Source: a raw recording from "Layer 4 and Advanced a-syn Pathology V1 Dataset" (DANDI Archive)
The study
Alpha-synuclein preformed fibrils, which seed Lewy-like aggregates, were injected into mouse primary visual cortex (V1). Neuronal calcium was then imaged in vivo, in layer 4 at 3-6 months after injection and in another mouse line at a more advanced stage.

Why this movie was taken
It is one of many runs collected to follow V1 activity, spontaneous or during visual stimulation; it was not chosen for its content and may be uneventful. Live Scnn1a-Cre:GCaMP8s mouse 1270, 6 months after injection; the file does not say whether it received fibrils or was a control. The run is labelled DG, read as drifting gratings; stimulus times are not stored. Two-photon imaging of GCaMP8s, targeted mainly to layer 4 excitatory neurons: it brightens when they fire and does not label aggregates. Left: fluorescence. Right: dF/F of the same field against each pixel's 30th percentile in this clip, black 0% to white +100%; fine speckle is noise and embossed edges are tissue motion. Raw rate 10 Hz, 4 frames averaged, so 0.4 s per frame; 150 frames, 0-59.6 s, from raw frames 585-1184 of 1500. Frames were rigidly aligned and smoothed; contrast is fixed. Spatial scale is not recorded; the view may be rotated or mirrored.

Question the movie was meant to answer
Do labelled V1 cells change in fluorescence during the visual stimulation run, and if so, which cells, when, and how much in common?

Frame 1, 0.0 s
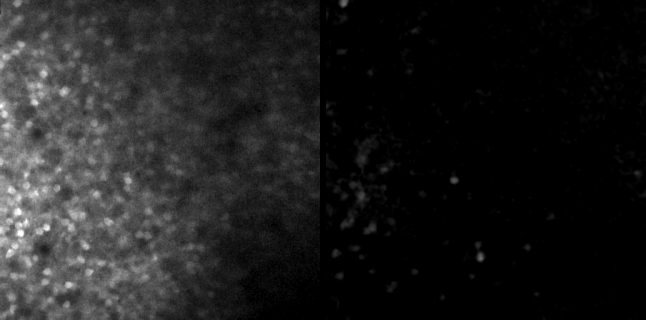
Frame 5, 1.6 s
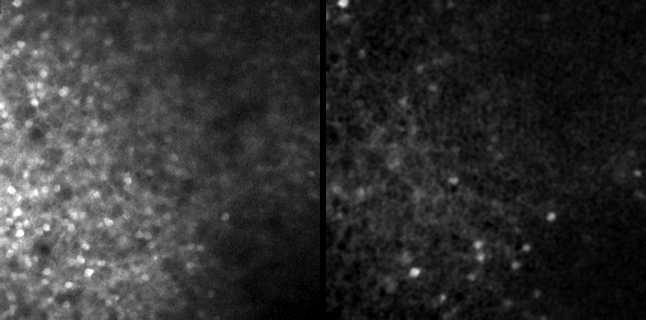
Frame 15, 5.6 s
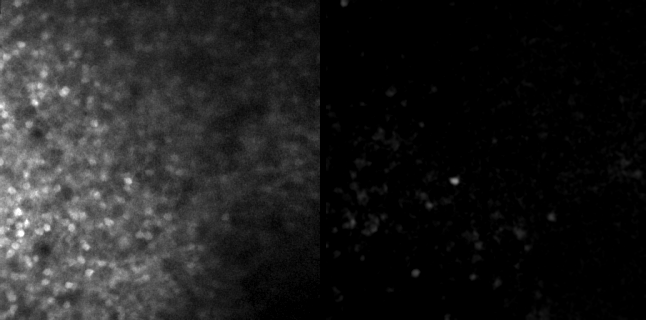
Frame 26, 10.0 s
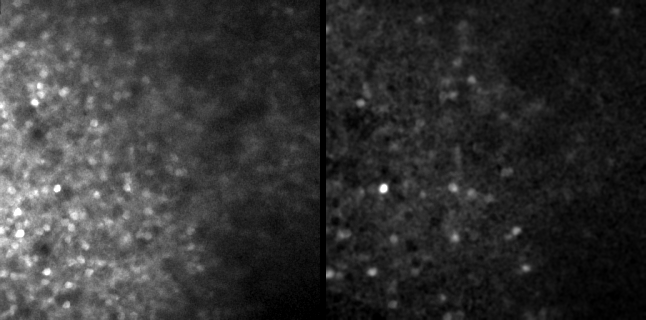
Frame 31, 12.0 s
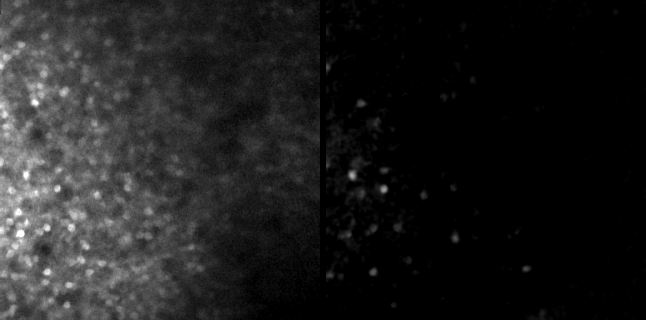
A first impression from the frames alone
The shared layer 4 signal follows a 4 s rhythm that individual neurons do not visibly share. Seen: the diffuse signal peaks near 2.8, 6.4, 10.0, 14.4, 18.4, 26.4, 30.8, 42.4, 46.8, 54.4 and 58.4 s. These times all fall within a narrow part of a 4 s cycle. The strong neurons switch on and off on other schedules, before the shared signal (17.2 s) or long after it (20.8-23.6 s). Known: neuropil pools many axons and dendrites, and in layer 2/3 it follows gratings more reliably than single cells do. Inference: each grating probably drives the summed input on every cycle but suits only a few cells, so the missing stimulus clock might be recovered from the neuropil.

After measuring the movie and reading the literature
Layer 4 background glow follows a four-second beat
In some runs labelled as grating stimulation, the diffuse glow of visual-cortex tissue rises and falls about every four seconds while the strongest single neurons do not flash on every beat, most likely an ordinary stimulus-locked background signal.

The strict test for a four-second rhythm in the shared signal is passed in two of four grating-labelled runs and in neither of two spontaneous runs. Decisive tests could not be made: there is no stimulus log, no laser monitor, and only 60 s of each run.

In this movie of mouse 1270, 0.25 Hz holds 28% of the variance, thirteen times its neighbours. Fourteen of fifteen 4 s windows agree in phase, and pixels away from cell bodies carry it as strongly. Mouse 1965 shows it at 4.00 s. A second 1270 run is weak and mouse 1998 is not significant.

Timing is nearly the same over the field and amplitude grows with brightness, unlike a pure light leak. Motion lacks the line here. Averaging four frames could alias a faster rhythm, but it would need nearly 60% raw modulation. Stimulus-entrained vasomotion at this frequency is published (PMC11023696). It remains possible, since quiet somata follow their surround with gain 0.90; differing soma gains and 20% jumps within 0.4 s argue against it as the whole cause. That is judgement.

The single-neuron contrast is half right. None of the thirty strongest cells has 0.25 Hz as its top corrected frequency, and artificial every-cycle responses of 20% would have been found in 90% of cells. So strong neurons do not give large responses on every beat. But uncorrected somata do share it, and corrected somata exceed control spots without somata, 59 of 350 against 110 of 1050 passing p<0.05. The choice of subtraction moves the share of rhythmic cells from 30% to 1.7%. Pooled event onsets lock to exactly 4.0 s in mouse 1965, the best of 56 periods; in this movie 4.0 s ranks seventh.

The best reading is ordinary: a stimulus cycle drives pooled dendrites, axons and blurred cells on most cycles, with large single-cell transients on only some. Locking to a stimulus is likely; that gratings cause it, and that each suits few cells, is untested. The period can be recovered, not the onset or orientation.

No source paper was found. The nearest result opened is PMC6971207, where stimulus-driven layer 4 neuropil in the same Cre line departs from somata; PMC5519560 reports more reliable neuropil in layer 2/3. What remains new is only that a period can be read from unlabelled clips. Injection status is unknown, so nothing here bears on alpha-synuclein.

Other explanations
1. Stimulus-entrained blood absorption: about 10%. Vasomotion at 0.25 Hz is published (PMC11023696). Predicts near-uniform multiplicative change. For: quiet somata gain 0.90, proportional amplitude. Against: soma gains differ reproducibly (split-half r=0.70) and changes of 20% occur in one 0.4 s frame, which I judge too fast; at frame 67, 28 of 165 quiet bright somata rose less than half as much as their surround, though only 10 of 165 at frame 47.
2. Monitor light: about 5%. Should add equal counts; amplitude scales with brightness (r=0.94, 0.90, 0.86, 0.69 in the grating runs). An added part of about 4 counts in this movie and 1965 is not excluded and is a sizeable share of amplitude in the darkest tissue.
3. Laser, focus or motion: about 4%. Motion traces lack the line here and spontaneous runs lack it; in 1998 image similarity carries 12% at 0.25 Hz, so that run is further weakened. No laser monitor is available.
4. Chance or a spontaneous slow rhythm: about 1-3%. Strict p=0.0013 here and 0.0004 in 1965, but few spontaneous clips.
5. Aliasing from averaging four frames: about 2%. A 2.25 or 2.75 Hz signal would appear at 0.25 Hz but pass at 0.12 or 0.10, needing 58-68% raw modulation.
6. For the single-cell contrast only: made by neuropil subtraction, about 50% contribution. Result runs from 30% to 1.7% of cells with the method, and regression can remove true in-phase soma responses.

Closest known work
Nearest: PMC6971207 (opened, passages). Scnn1a-Cre layer 4, GCaMP6f, gratings. Neuropil, read there as labelled dendrites, responds to the stimulus and follows VEPs while soma responses change the opposite way with familiarity. Same cell class and neuropil-soma contrast; differs in phase-reversing gratings, learning design, prism imaging and known timing.
PMC5519560 (opened, passages): layer 2/3 V1, drifting gratings; neuropil responses stronger and more reliable than adjacent somata, coherent over at least 200 um. Same claim, other layer, known 0.5-0.6 s stimuli.
PMC7092962 (opened, passages): about 90% of layer 4 neurons respond to drifting gratings over a full set; argues against reading the cells here as unresponsive.
PMC11023696 (opened, passages): vasomotion entrained at 0.25 Hz after training; a rival.
PMC8643497 (abstract only): cortical dysfunction in synucleinopathy, striatal seeding; not this comparison.
Left as new: only that a likely stimulus period can be read from unlabelled archive clips, in 2 of 4 runs.

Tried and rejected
- A vessel in mouse 1965 with no modulation looked like strong evidence, but its level (35.4) is the display's black floor, so it is clipped and was discarded.
- First onset test with 0.8x subtraction gave R=0.375; rejected because shared signal leaks through. Control spots without somata also give events (30 against 163).
- Per-cell shift null (p=0.002) ignores cells firing together; replaced by rotating whole cycles (p=0.034), then weakened by the period scan (rank 7 of 56).
- 'Dark' inactive somata as proof against a gain change: few when counted (10 of 165 at frame 47, 28 at 67, 9 at 107), so downgraded.
- A common phase across runs, to show locking to acquisition start, failed.
- Could not run: all 1500 raw frames, stimulus log, laser monitor, eye or running data. Fields are 60 s clips resized and rigidly aligned; resizing or alignment would not create a field-wide periodic brightness, and the dF/F panel was not used.

